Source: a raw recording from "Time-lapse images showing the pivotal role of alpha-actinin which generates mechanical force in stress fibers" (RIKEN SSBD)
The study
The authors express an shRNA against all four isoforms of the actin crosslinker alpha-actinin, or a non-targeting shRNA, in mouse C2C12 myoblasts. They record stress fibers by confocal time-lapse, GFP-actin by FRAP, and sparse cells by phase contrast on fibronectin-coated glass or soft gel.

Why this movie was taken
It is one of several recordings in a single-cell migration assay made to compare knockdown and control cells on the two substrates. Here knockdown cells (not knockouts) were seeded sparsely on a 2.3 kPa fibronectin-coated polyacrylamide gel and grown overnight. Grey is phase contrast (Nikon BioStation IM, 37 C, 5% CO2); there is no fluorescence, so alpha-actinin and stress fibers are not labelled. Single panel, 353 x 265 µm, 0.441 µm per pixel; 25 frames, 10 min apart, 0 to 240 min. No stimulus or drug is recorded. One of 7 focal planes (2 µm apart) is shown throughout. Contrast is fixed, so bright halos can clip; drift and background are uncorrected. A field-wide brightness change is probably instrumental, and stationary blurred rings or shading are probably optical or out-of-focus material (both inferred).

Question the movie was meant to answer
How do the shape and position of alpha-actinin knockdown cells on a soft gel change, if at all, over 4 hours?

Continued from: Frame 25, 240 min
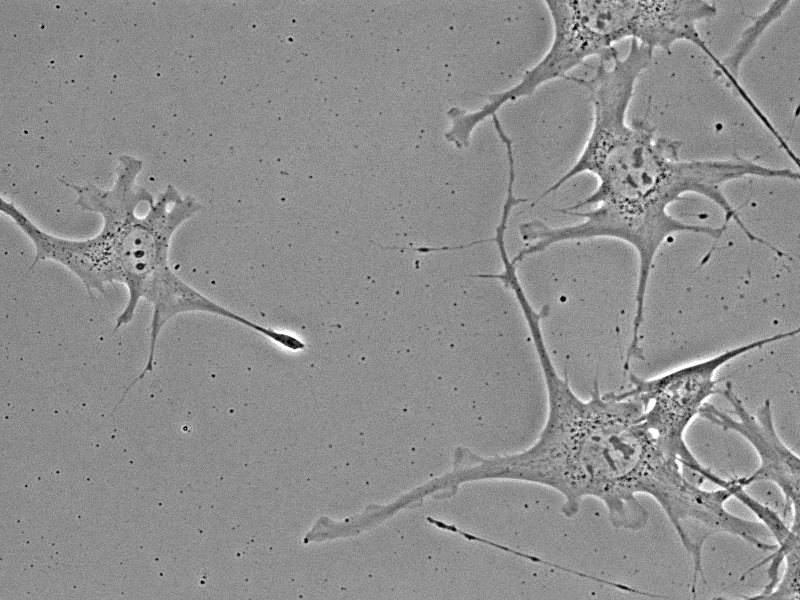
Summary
These myoblasts crawl by balancing protrusion at several arms against adhesions that resist actomyosin contraction. From 0 min they were spread, with curved edges strung between anchored tips. Fans formed and collapsed along their arms throughout, and some appeared to travel outward at about 2 µm/min (20-70 min). Body movement was slower and uneven.

The isolated cell lost a fork prong by 140 min, built a broad lamella by 180, advanced toward it and drew in its tail by 240. The field-edge cell's lower arm touched the large cell by 70 min; the cell lost its upper arm and left view by 180, then a body returned along the surviving arm by 220. The large cell kept its left arm anchored for 4 hours.

The uppermost and isolated cells each travelled about 50 µm net, while the large and middle cells moved under 20 µm.

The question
The movie answers this partly. These knockdown cells changed shape continually and could shift position. The isolated cell went from elongated and forked (0 min) to a lobed front with a bulb-ended tail (240). Its nucleus took an indirect path, visible at 30, 120 and 180 min, and moved fastest from 170 to 190. The uppermost cell moved mainly between 60 and 200 min, while the large cell reshaped nearly in place. Stationary debris rules out stage drift as the cause.

Control cells on the same gel overlap with this. In two non-targeting recordings, four cells travelled from about 9 to over 80 µm, and they too had long tails and shifting fans. With so few cells, most here touching neighbours and some cut off by the field edge, no difference can be assigned to alpha-actinin loss. Without glass recordings and labelled adhesions, nothing can be assigned to gel softness either.

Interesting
1. Fans repeatedly lay about 20 µm farther out along an arm after 10 min, and thinned tips then refilled. They could be actin waves carrying material to the tips: in neurons such waves run at 2-3 µm/min, two to three per hour (PMC5741660). I am moderately confident, because here outward steps alternated with new fans nearer the body, so sampling could mistake separate fans for one. In a control cell one fan moved outward over three successive frames (about 2.3 µm/min), so the behaviour does not need alpha-actinin loss. On suspended fibers, ruffles on fibroblastic cells move at about 6.6 µm/min (PMC7374753), too fast to follow at 10 min. Image GFP-actin every few seconds, with and without Arp2/3 inhibition, in both genotypes.

2. A beaded strand below the large cell persisted for 4 hours while its beads changed position or shape. It ran to the branch of the large cell's left arm, hung by a fine thread at 150-160 min and ended free by 170-180; a thread reappeared briefly around 190-210. It could be a retraction fiber being shed, with membrane pearling. Its attachment to the arm is visible, but whether cytoplasm is continuous, and what holds its other end, are not. Membrane and actin labels with photobleaching would test this.

3. The field-edge body apparently recoiled, then returned along its retained arm. An old anchor may store a route back, making reversal likelier than a new direction. My confidence is low to moderate: it is one event, partly out of view. Traction force microscopy with laser cutting of the retained arm, in a wider field, would test whether that anchor pulls the body.

